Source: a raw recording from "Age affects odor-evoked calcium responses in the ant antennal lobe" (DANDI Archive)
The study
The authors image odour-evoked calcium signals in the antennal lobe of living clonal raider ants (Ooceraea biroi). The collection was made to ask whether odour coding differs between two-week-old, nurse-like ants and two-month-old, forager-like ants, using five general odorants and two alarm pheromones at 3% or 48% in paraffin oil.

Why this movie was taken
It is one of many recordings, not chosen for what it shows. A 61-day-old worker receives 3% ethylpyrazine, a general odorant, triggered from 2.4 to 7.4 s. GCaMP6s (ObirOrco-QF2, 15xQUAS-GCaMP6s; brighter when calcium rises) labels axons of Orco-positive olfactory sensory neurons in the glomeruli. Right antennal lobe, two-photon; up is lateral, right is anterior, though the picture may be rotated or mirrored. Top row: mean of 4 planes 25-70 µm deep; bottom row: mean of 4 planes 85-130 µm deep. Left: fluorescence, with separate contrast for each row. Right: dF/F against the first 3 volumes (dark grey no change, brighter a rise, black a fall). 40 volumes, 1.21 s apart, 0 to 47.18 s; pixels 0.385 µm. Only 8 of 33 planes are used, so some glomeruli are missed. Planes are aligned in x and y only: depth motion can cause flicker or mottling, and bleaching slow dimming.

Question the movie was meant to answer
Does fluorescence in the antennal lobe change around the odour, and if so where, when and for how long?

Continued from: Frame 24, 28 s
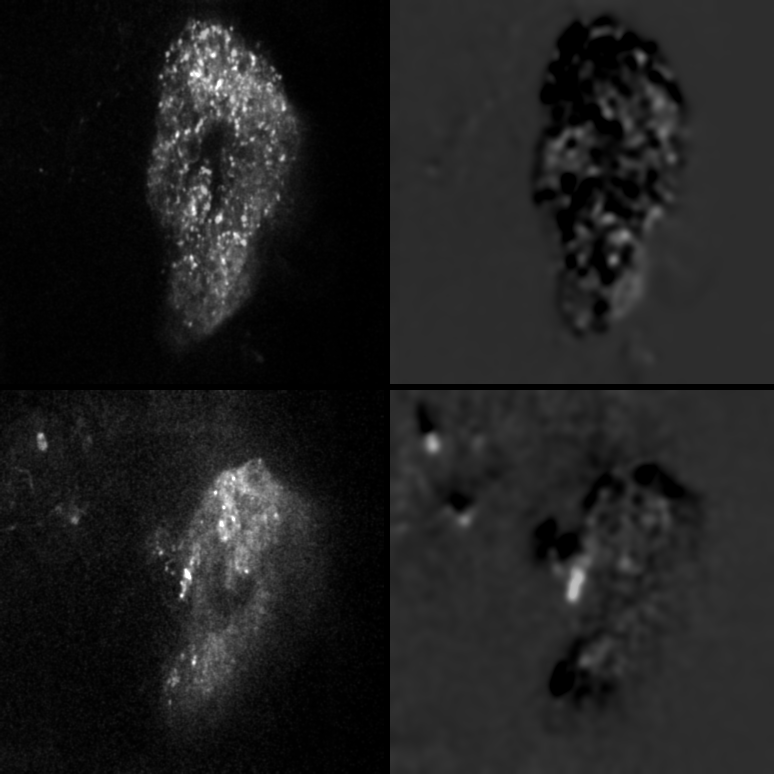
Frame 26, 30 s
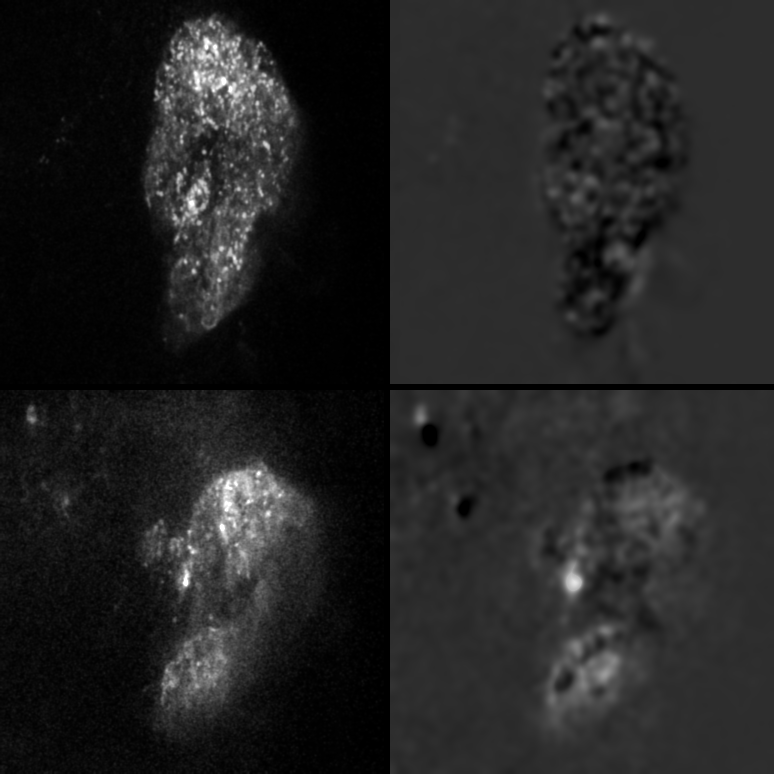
The tissue rebounds from its medial excursion, and the deep terminals brighten again about 23 s after odour ended. The return starts slowly: at 29 s the labelled spots outside the lobe move only partway back, the deep dimming eases a little and the shallow axons still match the displaced arrangement. By 30 s those spots have swung well laterally, the small posterior cluster regains its rounded outline near baseline, and the lateral region and medial cluster rise together, the latter around dark holes and by about 20%, more than during the odour.

In the shallow lobe, puncta become dense again and a ring of axons stands out around one glomerulus, as it did at 4 s. A rebound without odour can therefore raise the same deep regions as much as the odour period did. The match is only partial: the medial rise now fills the anterior part of the cluster rather than the row of puncta on its posterior side, a pattern closer to that at 11 s. My possible odour response at 4 to 7 s is weakened further, though a small calcium component cannot be excluded.

The compact spot shortens and rounds but stays bright, so its shape again follows displacement while its cause remains unresolved.

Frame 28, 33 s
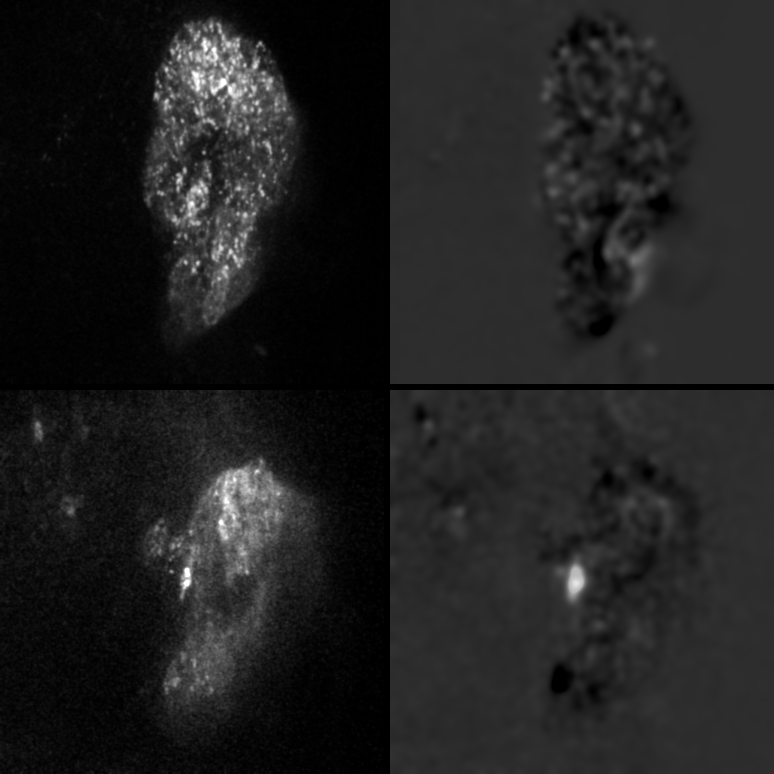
The tissue shifts again about 25 s after odour ended, and the deep terminals lose their last rise without any glomerulus responding. The fading begins before the labelled spots outside the lobe move: at 31 s those spots are still lateral, yet the medial cluster has already weakened and darkened at its posterior edge. By 33 s the spots have swung medially, the cluster is slightly below baseline with a darker posterior edge, and only a faint ring remains in the lateral region. The spots' position therefore does not fully predict the rises; different parts of the tissue probably shift in depth by different amounts. In the shallow lobe, rim-like outlines replace puncta on the medial end's anterior flank while its tip darkens.

The compact spot is already elongated at 31 s, so its shape does not simply follow the outside spots. It stays bright at 33 s although those spots nearly match their baseline positions. Sustained calcium in a few axons could explain that, but a depth offset at the spot itself could persist even when tissue outside the lobe has returned.

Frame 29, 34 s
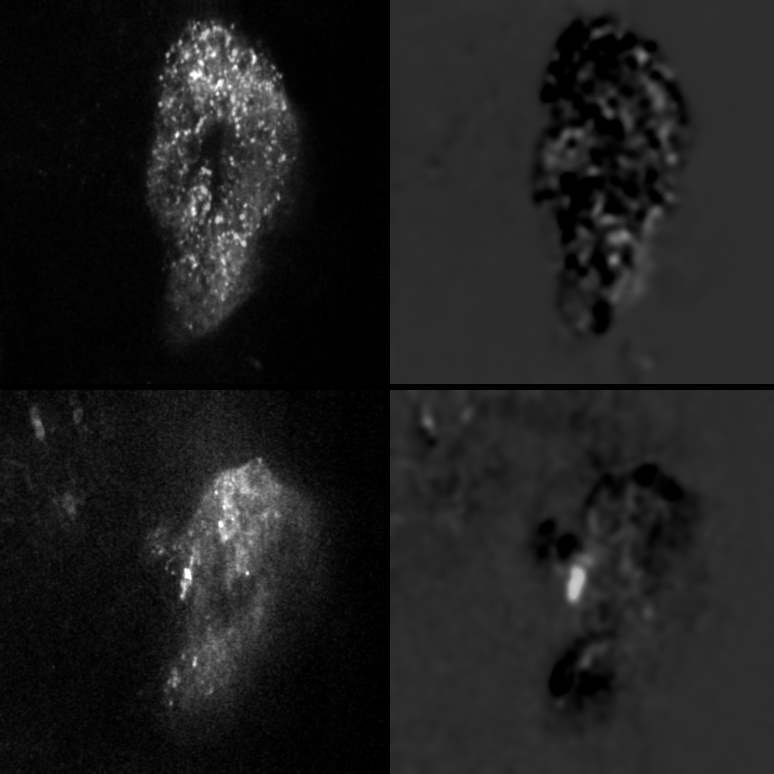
The brain jumps again about 26 s after odour ended, and the sensory axons are abruptly resampled rather than silenced. Within one volume the shallow puncta become sparse, the central axon-poor gap widens and dark holes scatter through the lobe, much as at 2, 18 and 28 s. The rim-like outlines on the medial end's anterior flank break up. In the deep planes the small posterior cluster and medial cluster fall far below baseline together, while fine fibres appear behind the lobe. Calcium clearance would not rearrange axons and reveal fibres in one step, so a depth change is the better reading.

The brightest labelled spot outside the lobe now stretches across both its lateral and medial positions, and the spots move back only slightly, remaining medial of where they settle between jumps. Every sparse shallow pattern so far has come with such a medial offset, but similar offsets at 13, 23 and 33 s left the shallow axons dense, so the spots do not measure the depth of the shallow lobe.

The compact spot stays bright and elongated while the cluster beside it darkens. Sustained calcium in a few axons remains plausible, but those axons may simply lie at a depth less affected by the jump.

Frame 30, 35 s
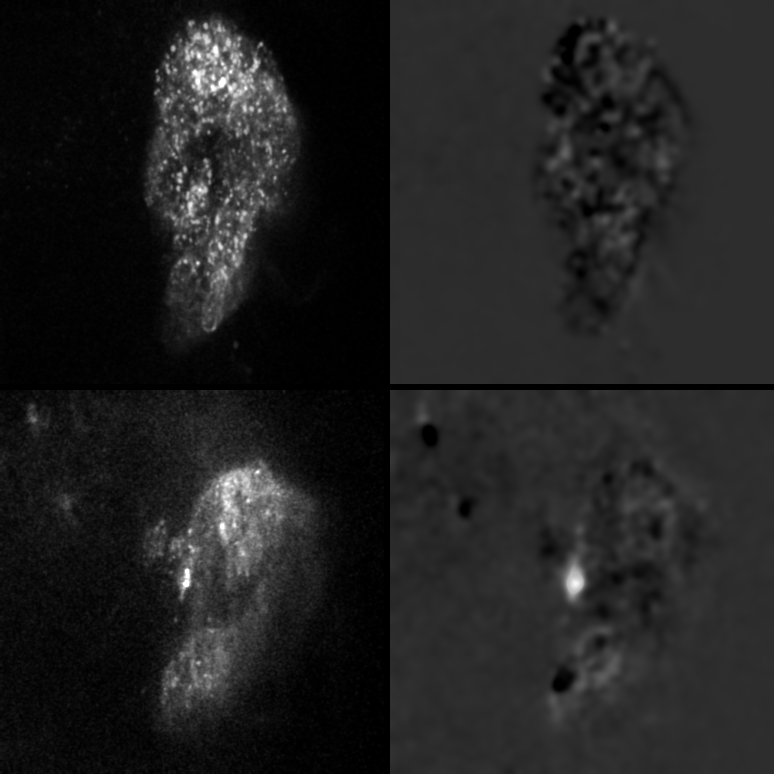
The brain rebounds from its jump about 28 s after odour ended, and the deep terminals recover together rather than one glomerulus responding. Within one volume the small posterior cluster regains its outline just below baseline. The medial cluster goes from far below baseline to patchily above it, around dark holes and a dark posterior edge, while the fine fibres behind the lobe fade. In the shallow lobe, axonal puncta become dense again, and a narrow closed outline reappears near the medial end, much as at 0 s, probably the rim of a small glomerulus or folded axon bundle. Separate receptor classes would not recover in step while anatomy was redrawn, so the earlier depth is probably partly restored.

The labelled spots outside the lobe return to the lateral positions where they settle between jumps, which fits a rebound of the whole tissue.

The compact spot remains bright but becomes shorter and tapered, as it usually does when those spots are lateral. Movement clearly shapes it; sustained calcium in a few axons remains possible.

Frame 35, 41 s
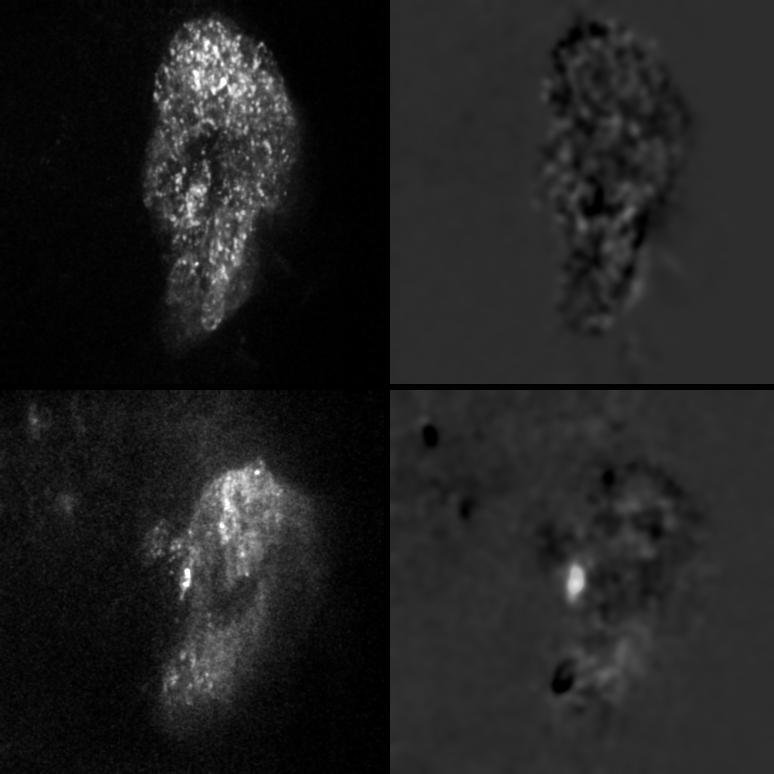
The brain keeps making small, rapid shifts 29 to 34 s after odour ended, and no glomerulus responds. The medial shallow lobe shows this best: its axons darken at 36 s beside a small anterior rise, partly recover, and at 39 s a smooth rise fills the anterior flank. By 40 s a narrow band along that flank is far below baseline, and by 41 s only a faint outer rim is raised. Calcium clearance should return terminals towards rest, not take them sharply below it within one volume, so the lobe's edge is moving.

The labelled spots outside the lobe stay mostly lateral of baseline, so these shifts probably include depth motion or deformation. In the deep planes the medial cluster keeps its dark posterior edge, while its rise becomes diffuse and spreads anterolaterally, crossing the cluster's outline.

The compact spot stays bright throughout. Sustained calcium in a few axons remains possible, but so does lasting displacement.

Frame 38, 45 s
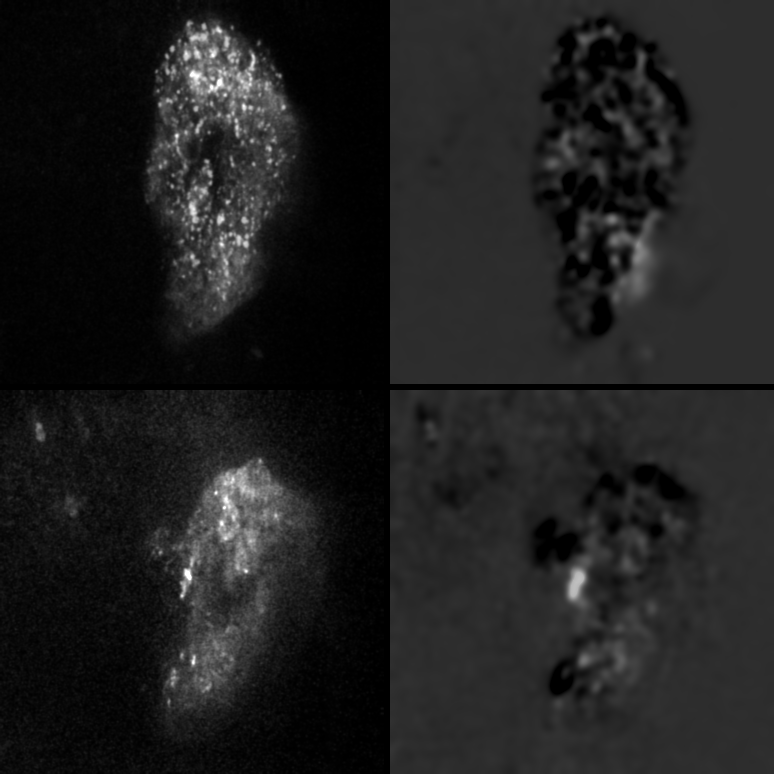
The brain makes another fast jump about 37 s after odour ended, and the sensory axons are again resampled rather than responding. It is nearly steady from 42 to 44 s, with the labelled spots outside the lobe lying laterally, although the shallow lobe's medial end is already changing: its anterior flank rises and its tip darkens. By 45 s the spots swing medially, close to baseline. The shallow puncta become sparse, dark holes spread through the lobe and the flank rise widens. The deep posterior cluster and the lateral region's outer rim fall far below baseline together, which separate receptor classes would be unlikely to do in one volume.

Similar sparse patterns at 2, 18, 21, 28 to 29 and 34 s make these jumps recurrent but irregular. The first came before odour could act, so they are probably the ant's own movements rather than a delayed odour effect. Unlike at 34 s, the medial cluster keeps its patchy rise, so the tissue probably tilts or deforms differently each time.

The compact spot elongates but stays bright, its cause still unresolved.

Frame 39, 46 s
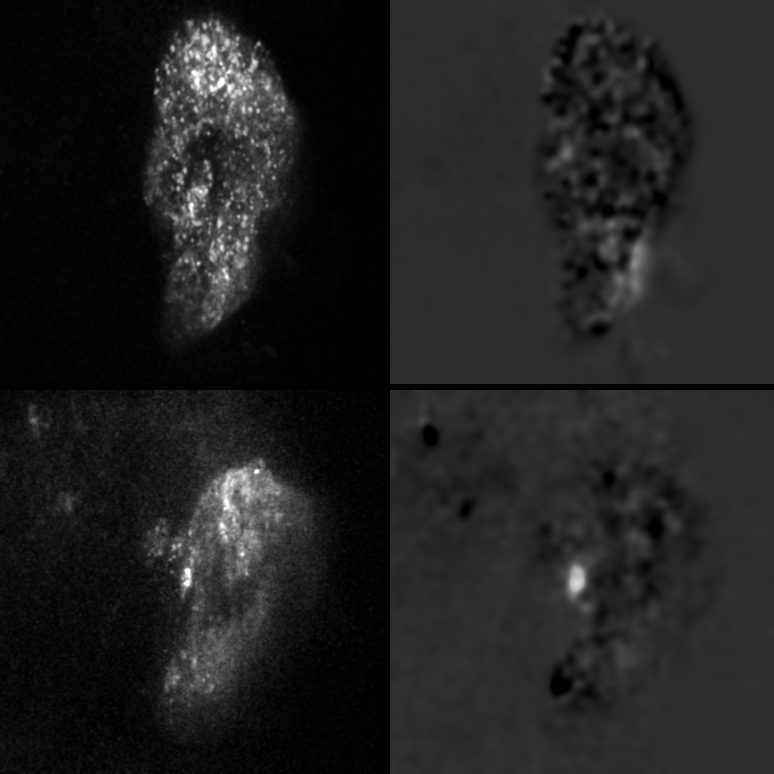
The brain rebounds from its jump about 39 s after odour ended, and the sensory terminals again recover together rather than one glomerulus responding. Within one volume the shallow puncta become dense, the small posterior cluster regains its outline near baseline, and the dark rim of the deep lateral region largely fades. The labelled spots outside the lobe swing laterally, leaving dark marks where they lay at baseline, so tissue position has changed along with the signal.

The medial cluster goes the other way: its patchy rise fades towards baseline, though its dark posterior edge remains. Opposite changes in neighbouring regions fit the tilt or deformation I suggested. In the shallow lobe, the flank rise narrows to a band along the edge and the dark tip shrinks.

The compact spot shortens but stays bright, over 30 s after it appeared. Such persistence would require continuing activity in a few axons or a lasting displacement; neither its late onset nor its duration points to ethylpyrazine.

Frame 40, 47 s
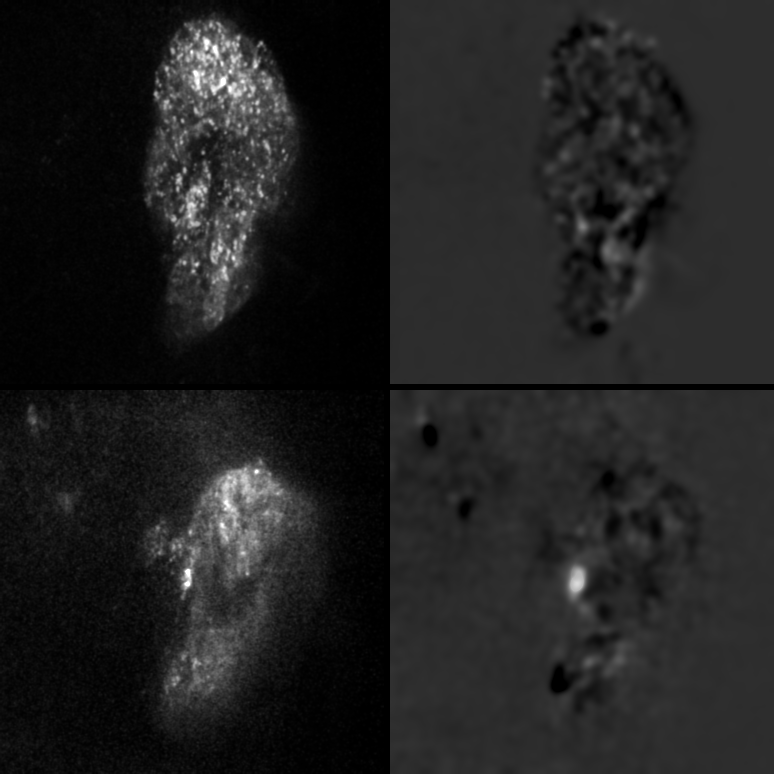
The recording ends about 40 s after odour with the brain still settling and no glomerulus convincingly responding. The labelled spots outside the lobe barely move, yet the medial shallow axons change again: lengthwise streaks return, the flank rise thins to a faint edge, and its lateral part drops sharply below baseline. A small rounded patch beside it, already present at 46 s, brightens slightly. Calcium in one small glomerulus could do that, but the dark bands bordering it fit axons shifting in depth or deforming. In the deep planes the medial cluster regains a streaky rise beside its unchanged dark edge.

The compact spot is still bright, so it never returns to baseline after appearing. Continuing activity in a few axons cannot be ruled out, but the same bundle is bright from the start in two other recordings of this ant, which favours a lasting displacement that brought it into the averaged planes.

In these planes, then, the only odour-timed candidate is the weak deep rise at about 4 to 7 s. It barely exceeded the brightness at 0 s except in edge puncta, came with a small displacement, and the same regions later rose without odour. A small response to 3% ethylpyrazine, or one in unsampled glomeruli, cannot be excluded.

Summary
Orco-positive sensory neurons carry odour signals from the antenna to glomeruli in the antennal lobe. When an odorant opens their receptor channels, calcium enters the axon terminals and GCaMP6s brightens. At 0 s the terminals showed only mixed small fluctuations, and at 2 s, before odour could act, the tissue had already jumped. While odour was on, the deep medial, lateral and small posterior clusters rose together from about 4 s to roughly 10 to 15% above baseline, little above their 0 s brightness. A row of puncta beside the medial cluster climbed to nearly 60% at 7 s. All had fallen to half or less by 8 s. The medial and lateral regions brightened again at about 11 s and 30 s without odour, so the first rise is weak evidence for a response.

Movement dominated the record. At 2, 18, 21, 28, 34 and 45 s shallow axons abruptly switched to nearly the same sparser arrangement, then largely recovered within one or two volumes, which calcium clearance would not do. One compact spot, where the small posterior cluster meets the main lobe, brightened from about 10 s and stayed bright to 47 s, changing shape as the tissue moved.

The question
The movie answers this only partly. Fluorescence did change around the odour: the deep clusters rose weakly between about 4 and 7 s and fell by 8 s. I cannot assign that rise to ethylpyrazine. A third of its baseline came from the displaced volume at 2 s, the lobe sat about 0.3 µm off position from 5 to 7 s, the same regions rose later without odour, and a second recording of the same odour in this ant shows no matching rise. By contrast, in another ant one deep glomerulus answering 3-hexanone filled evenly by 5 s and stayed above half its peak for over 10 s after odour; nothing here resembles that. The shallow lobe showed no glomerulus-wide rise. The longest-lasting rise, the compact spot at 16, 23, 34 and 47 s, began about 2 s after odour ended, so its timing does not suggest a direct response. The 34 s frame shows how strongly displacement alters the signal. A small response, or one in unsampled planes, remains possible.

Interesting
First, the compact spot stayed bright for about 37 s. The same elongated bundle is bright from the first volume in two other recordings of this ant, so bright axons displaced into the averaged planes are more likely than continuing activity, though I cannot exclude the latter. Aligning the full stack in depth, alongside a calcium-insensitive label, would separate them.

Second, bright axons at the posterior edge of the deep medial cluster at 0 s dimmed from about 8 s, as the beaded process, the fine fibres and then the compact spot appeared. They were far below baseline by 13 s and mostly dark afterwards, apart from a partial return at 30 s. A lasting depth offset setting in at 7 to 10 s would explain all of these; spontaneous activity that then quietened would explain only the axons. Longer pre-odour recordings and blank-air trials, with depth correction, would test this.

Third, the fast jumps recurred irregularly, from about 2 to 16 s apart, and the first preceded the odour. I am fairly confident they are displacement, but their source is a guess: muscle, gut or other body movement. Filming the ant during imaging, including trials without odour, would show what drives them and whether odour alters their rate.

